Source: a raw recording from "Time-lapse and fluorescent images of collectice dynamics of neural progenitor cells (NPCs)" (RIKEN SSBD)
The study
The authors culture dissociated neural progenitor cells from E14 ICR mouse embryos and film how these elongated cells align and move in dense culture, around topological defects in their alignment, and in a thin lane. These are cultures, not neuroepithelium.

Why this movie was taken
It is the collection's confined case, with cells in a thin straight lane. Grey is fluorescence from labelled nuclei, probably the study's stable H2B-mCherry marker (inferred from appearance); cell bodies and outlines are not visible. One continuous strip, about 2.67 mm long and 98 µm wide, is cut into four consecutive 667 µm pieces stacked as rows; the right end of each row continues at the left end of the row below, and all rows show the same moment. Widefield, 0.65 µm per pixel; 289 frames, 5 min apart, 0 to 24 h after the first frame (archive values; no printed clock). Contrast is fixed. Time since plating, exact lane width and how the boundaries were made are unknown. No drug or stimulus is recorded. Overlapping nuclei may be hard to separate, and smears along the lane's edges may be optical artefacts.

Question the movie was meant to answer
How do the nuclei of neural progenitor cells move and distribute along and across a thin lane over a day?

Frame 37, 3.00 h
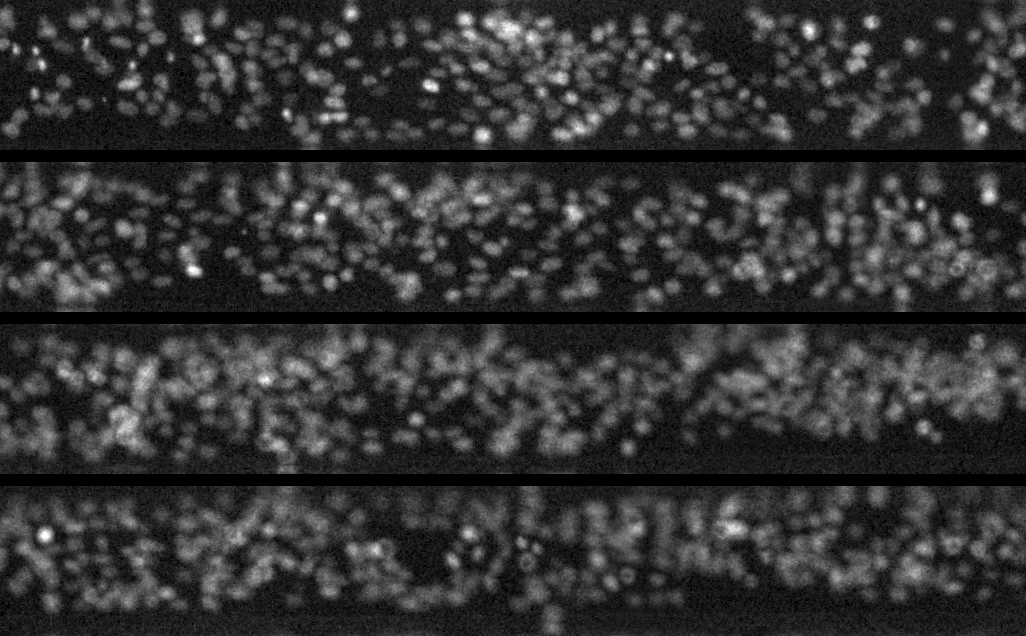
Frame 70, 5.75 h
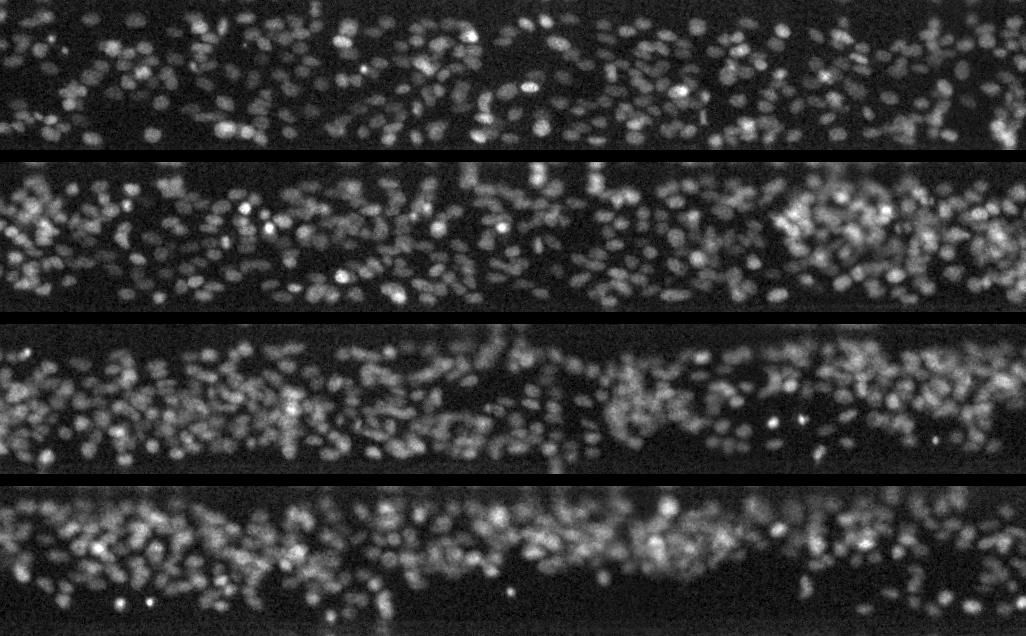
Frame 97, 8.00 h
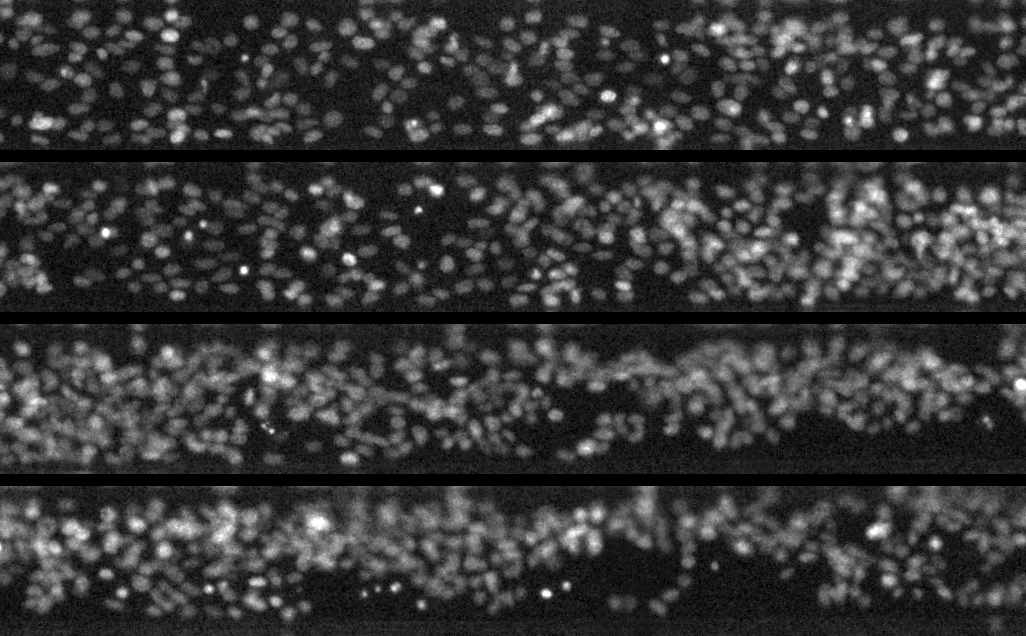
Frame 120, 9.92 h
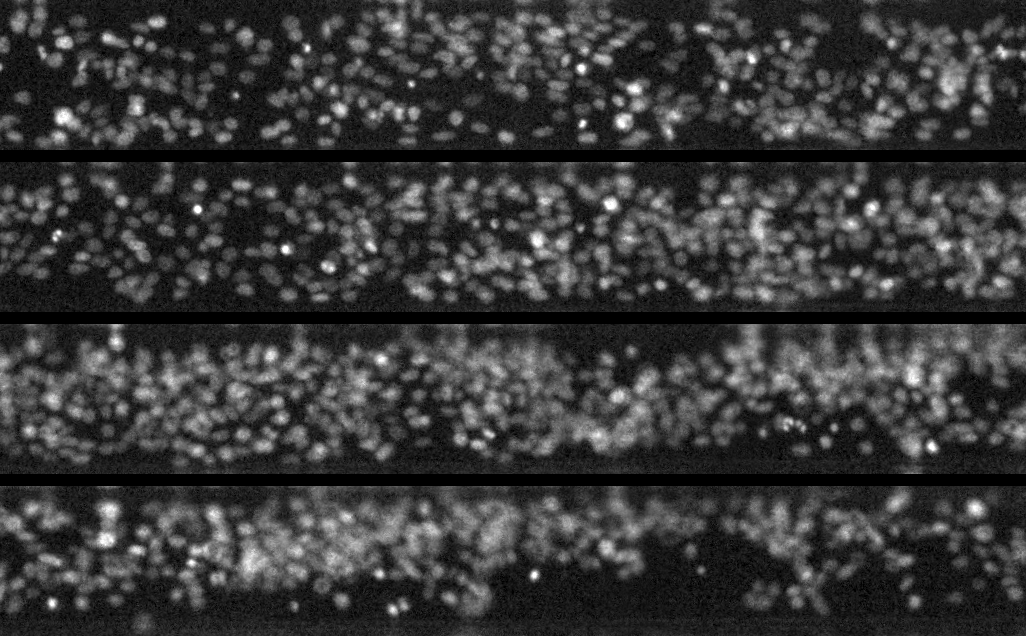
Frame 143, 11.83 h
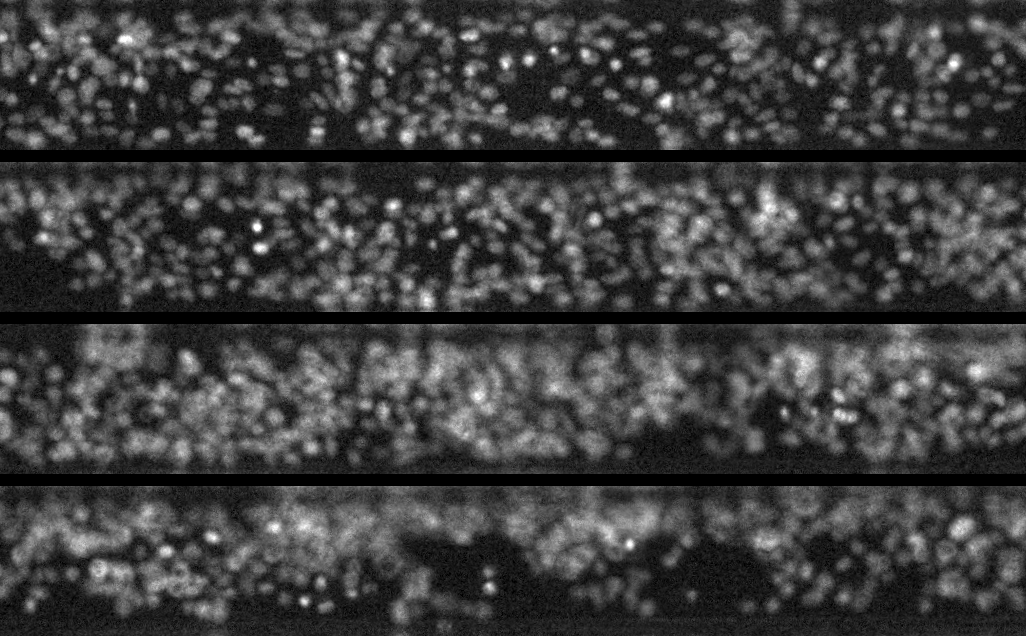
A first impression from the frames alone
One segment breaks the handedness rule and acts as a source and sink of cells. Seen: in the second piece, cells at both walls head mainly toward the strip's end for hours. Cells at one wall therefore part from first-piece neighbours and meet oncoming third-piece cells. The start of the second piece thins and its end crowds, clearly by 6.8-8.8 h. Inference: a stable domain boundary in direction of travel can exist in a straight, featureless lane and create density contrast by flow alone. If handedness were strictly cell-intrinsic, this segment should not persist, so local following behaviour or history must be able to override it.

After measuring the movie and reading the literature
A wrong-way stream piles up brain progenitors
In one thin lane of mouse neural progenitor cells, where cells tend to run one way along each wall, one stretch of one wall carried most tracked cells the wrong way for several hours, and the cell signal tended to fall where the streams parted and rise where they met.

What could not be tested comes first: one lane, one event, no second lane movie, no view of cell bodies, and no measure of a single cell's own handedness. The cause stays open.

The movement itself is real. Neural progenitor cells here mostly ran toward the strip's start along the upper wall and toward its end along the lower wall. In the second piece the upper wall did the reverse: at 2-7 h, 32 of 43 fast tracks went toward the end, against 12 of 55 and 5 of 35 in the pieces on either side. A scan for such a block beats chance even when neighbouring tracks are permuted together (p = 0.0016), and an index that needs no linking agrees. Drift or cutting the strip into rows cannot make neighbours disagree in the same frames, and the seams are continuous.

Three details need correcting. Only the upper wall is unusual; the lower wall moves as elsewhere and loses its bias by about 7 h. The bias is not clearly unbroken: tracks show 11/22 at 7-9 h, then 25/30 at 9-12 h, although the index stays positive. And the domain is not fixed: its front lay near 950 um at 2 h, 1250 um at 5-6 h and 1650 um at 9.5 h, with a step back in the track fit between.

The source-and-sink idea is partly supported. Relative intensity fell from 0.97 to 0.68 in the first third of piece 2 and rose from 1.01 to 1.40 in the last third. Flux divergence correlates with density change at 2-8 h (r = 0.62, none of 17 shifts as high; r = 0.60 after frame normalisation). Against it, signs agree in only 11 of 18 bins (4 of 6 in piece 2), the slope is about one half, two other windows are not significant, and nucleus counts hardly change. Widefield overlap hides stacked nuclei and fast wall cells are undertracked, so the budget is not closed.

The lane is not featureless. A fixed notch of about 14 um narrows the lower side at the source and a small upper-wall notch lies near the early meeting point. They last all day, so are not sufficient, but may have started or pinned the block; walls are known to steer these cells (PMC11923915).

That paper, the nearest opened, gives single-cell reversals every one to two hours. Five hours of bias suggests collective memory; following was not seen. Finite opposed streams and crowding where streams meet are known. What is left as new is one transient wrong-way block with a partial density budget.

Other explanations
1. Artefact (drift, stitching, aliasing, averaging, excerpting): against - neighbours move oppositely in the same frames, seams are continuous, the streaks are visible in kymographs, the shuffle range is tight. Widefield projection merges stacked nuclei, so it can distort density but not make one wall segment reverse. Cutting the strip into rows cannot make it, though piece borders are arbitrary and make the domain look neater than it is. 0.03.

2. Wall irregularity as the cause: for - source at a lower notch, early meeting point near an upper notch; lower-wall right-movers at 600-750 um drift toward the upper side (vy -10.9 +/- 4.0 um/h, n=10, one of many bins tested); NPC flow responds to ratchet/splay walls (PMC11923915). Against - notches last 24 h, the reversal does not; the front passed 1390 um; the source notch is on the other wall; mean cross-lane motion of all long tracks at the source is small (-2.0, +0.8, +3.7 um/h). Sole cause 0.15; contributor 0.45.

3. Density change mainly from division, death, focus or stacking: for - nucleus counts hardly change, sign agreement only 11/18, slope 0.5, piece 3 also brightens (243 to 416). Against - correlation beats all shifts and survives frame normalisation. 0.25.

4. No real handedness rule, just random same-direction domains: for - one lane; sides lose bias after about 12 h; lower wall of piece 4 is mostly empty. Against - upper wall outside piece 2 is leftward, lower wall of pieces 1-3 rightward in the first 5 h. A bias is shown, a rule is not. 0.3.

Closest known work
Nearest: PMC11923915 (opened): same cell type and H2B-mCherry marker, dense, confined; cells reverse about every 1-2 h; ratchet/splay walls make directed flow and density differences, read by mean intensity as here. Differs: flow is imposed by asymmetric walls; the passages read do not describe a transient opposite block in a lane. Left as new: one such block with its (partial) density budget.

PMC9120158 (opened): endothelial monolayers on grooves form antiparallel streams 100-150 um wide and about 300-450 um long; junctions needed. Same: streams of finite length. Differs: unconfined; no handed wall bias or density budget in the passages read.

PMC10695941 (opened): 1D model; right-movers at the left and left-movers at the right make immobile dense clusters. Same: converging streams make dense zones. Differs: theory with exclusion; here the front moves.

PMC7665040 (opened): theory of edge modes in active matter, not an NPC experiment.

PMC7153896, PMC5161303 (not opened; abstracts only): cells reversing or colliding on microlanes or quasi-1D paths.

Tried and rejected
Single-peak cross-correlation velocities are noisy where streams interpenetrate; first look only. The averaged correlation curves in a check had time and position axes swapped and are discarded. Nucleus counts saturate in crowded zones and do not confirm the density change. Flux windows 1-4 h and 7-12 h were not significant. My first claim of an unbroken 8-9 h reversal was narrowed after hourly counts: 11/22 at 7-9 h. Turning at the borders was not seen, but the tracker favours straight tracks. Mean cross-lane motion at the source is small and of mixed sign; only lower-wall right-movers drift. A wall-edge script failed and was rerun. fig4b has no walls.

